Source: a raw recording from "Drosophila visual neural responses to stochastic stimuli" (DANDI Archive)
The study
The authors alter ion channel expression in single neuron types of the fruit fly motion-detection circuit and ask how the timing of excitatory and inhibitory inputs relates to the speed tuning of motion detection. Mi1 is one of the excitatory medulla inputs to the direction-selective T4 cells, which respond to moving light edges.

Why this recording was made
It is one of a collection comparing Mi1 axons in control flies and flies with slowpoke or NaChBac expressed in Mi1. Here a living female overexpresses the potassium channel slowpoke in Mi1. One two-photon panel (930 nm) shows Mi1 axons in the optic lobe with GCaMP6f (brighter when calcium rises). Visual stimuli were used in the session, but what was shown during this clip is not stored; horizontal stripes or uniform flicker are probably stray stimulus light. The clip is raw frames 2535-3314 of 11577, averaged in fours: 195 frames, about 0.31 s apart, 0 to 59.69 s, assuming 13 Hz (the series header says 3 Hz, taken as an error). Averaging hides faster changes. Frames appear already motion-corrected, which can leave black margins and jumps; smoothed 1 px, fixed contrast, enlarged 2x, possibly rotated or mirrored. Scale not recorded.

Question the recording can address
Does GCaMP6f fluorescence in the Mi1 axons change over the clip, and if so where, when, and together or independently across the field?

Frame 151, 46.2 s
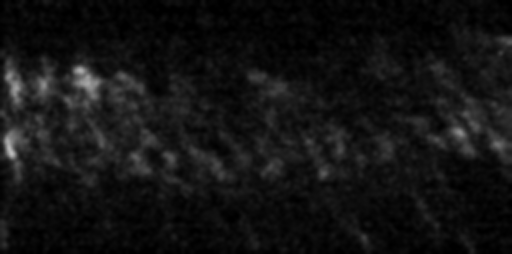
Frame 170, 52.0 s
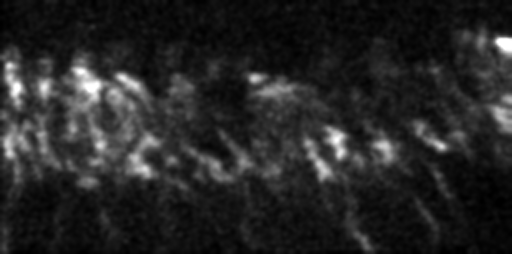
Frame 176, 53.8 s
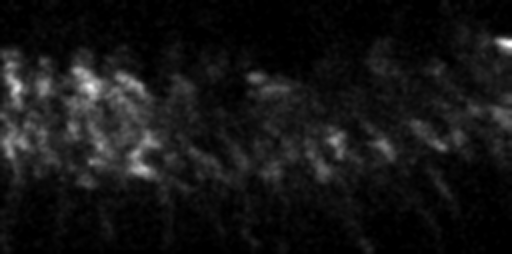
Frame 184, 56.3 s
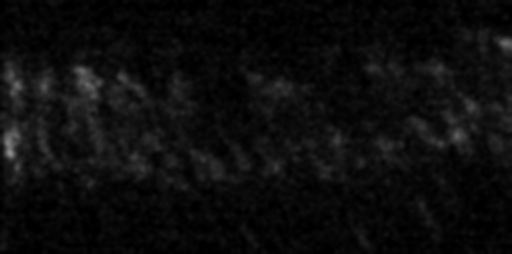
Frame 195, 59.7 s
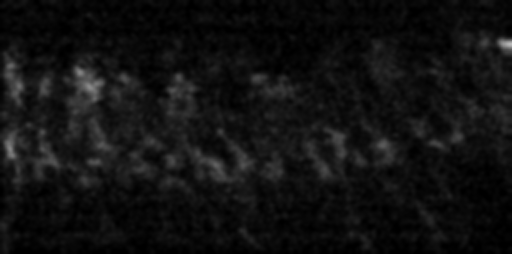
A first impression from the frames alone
One Mi1 column flares alone during the steady-light low, more strongly than in light-driven phases. Seen: between 56.9 and 57.2 s the clump more than triples. It peaks at about 57.5 s, is still clipped at 57.8 s and is near its earlier level by 59.7 s, while adjacent arbors stay at their low. One descending strand outshines its level in every sampled bright phase, such as 44.3, 52.0 and 54.5 s. Known: Mi1 follows light increments, and added slowpoke should tend to limit depolarisation. Inference: a spontaneous or very local depolarisation. If so, shared responses do not use the full calcium range of this axon, and extra potassium current does not prevent large events. Damage or an unseen local input is also possible. The background does not predict it, and it occurs once.

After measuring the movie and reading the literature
One visual column flares alone during the dim phase
Once in a one-minute clip of one fly with an extra potassium channel in its Mi1 visual neurons, a single column-wide patch of axon brightened several-fold for one to two seconds while its neighbours stayed dim; what set it off is unknown.

The tests that would settle the cause could not be run: no stimulus log, red reference or unaveraged frames. The source paper could not be opened either.

Mi1 neurons signal light increments to the motion-detecting T4 cells, one per column. In this slowpoke fly most Mi1 axons rise and fall together about every 10.2 s, as alternating bright and dim stimulation would give.

Seen: once, in one column, in one of seven dim phases, an upper clump and the strands below brighten within one 0.31 s step, peak at frame 188 and reach base by frame 194. Neighbouring windows on both sides change by 10% or less. A leave-one-cycle-out prediction from flanking axons misses by 20.9 robust SD; the largest earlier miss is 3.66. The picture did not move, the background did not change, and the lit structure is existing arbor. Four-frame averaging cannot make such a rise, although it hides the onset; the peak is clipped.

The stronger wording must be trimmed. The left strand exceeds all 186 earlier frames (2440 against 1478), but the right strand barely exceeds its maximum and one spot in the clump does not (2112 against 2160). Decay is uneven, with a small second rise at frame 192 that neighbours do not share.

Spontaneous or not is open. For: nothing happened here after six earlier falling edges. Against: axons at the margins also brighten in dim phases, and all three dim-phase hits in the five non-NaChBac movies fall 2-5 frames after a falling edge. A local or transition-linked trigger is therefore nearly as likely (about 0.42) as one without a local light cause (about 0.45). Injury is less likely, but the excerpt ends 2.2 s after the peak.

It is not unique in kind. No flare this strong appeared in five other movies, but the uniform test found three more hits here and five across the other three slowpoke flies. The control gave none by that test, but one by a looser test that exceeded that spot's other frames. The NaChBac fly shows repeated many-column events. I claim no genotype effect.

The nearest paper opened, PMC13211874, reports averaged Mi1 axon calcium responses under similar flashes. My searches found no description of an isolated Mi1 event; this is a limited search, and occasional single-neuron activity is generally unsurprising.

Conclusion: a real local calcium rise in one Mi1 column (about 0.92; calcium and single-cell origin inferred), cause unknown. What it says about slowpoke is untested.

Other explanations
1) Movement into plane: against - shift at most 1.3 px, same strands lit, neighbours flat; small axial movement of one column alone is unlikely; 2%. 2) Stray light, detector, splice: against - arbor-shaped, background flat, no duplicates; 1%. 3) Local visual stimulus or transition-linked response: for - stimulus not stored, right-margin and far-left axons brighten in dim phases, right-hand columns flare at frame 87 two frames after a falling edge, and all three dim-phase hits follow an edge within 5 frames; against - this column shows nothing after six earlier falling edges, no residual above 3.66 SD; about 42%. 4) Injury: for - abrupt and large; against - base regained by frame 194; later frames unseen; about 8%. 5) Presynaptic (lamina cartridge) input or another labelled cell type: fits equally, not separable.

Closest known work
Nearest opened: PMC13211874 (passages): GCaMP6f in Mi1 axon terminals, 5 s ON / 5 s OFF full-field flashes and ternary noise. Same: cell, compartment, sensor, similar 10 s cycle. Differs: averaged responses, C2 silencing, no slowpoke, no isolated event in the passages seen. Left as possibly new: a single column flaring alone. PMC6079023 (opened, passages): Mi1 calcium falls on L1 activation; no isolated event seen. PMC8248399 (opened, passages): slowpoke gain-of-function mutant, narrowed action potentials, irregular larval motor activity; other cells. PMC12487611 (opened, passages): NaChBac plateau potentials and reduced Kenyon-cell excitability; other channel and cell. PMC7485980 (opened, passages): serotonin in visual neurons; nothing on this. PMC8891015: abstract only.

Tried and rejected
Rejected: splice, field motion, background light, global brightening; a fixed off-response of this column (0 of 6 earlier edges). Corrected from my first version: I said the column followed a shared rise at frame 192; neighbours do not rise (0.91-1.04), only the following fall at 193 is shared, so it is not evidence against injury. I also said one weaker hit existed elsewhere in the main movie; there are three (frames 76, 87, 169); 169 and 87 lie in the right-hand region that varies with the stimulus. I had called the control's hit marginal; it exceeds that spot's other frames. Scans; the looser one (18) gives edge and one-frame hits. Positive case: NaChBac events. Cannot be run: unaveraged frames, rest of recording, stimulus log, red reference. Averaging and excerpting: averaging four raw frames cannot create a column-shaped rise lasting over six averaged frames, but hides its onset and any ripple; the 60 s excerpt ends 2.2 s after the peak and is about 7% of the recording, so it cannot give a rate or show later damage; clipping hides the true peak; the applied motion correction could not brighten one column only.

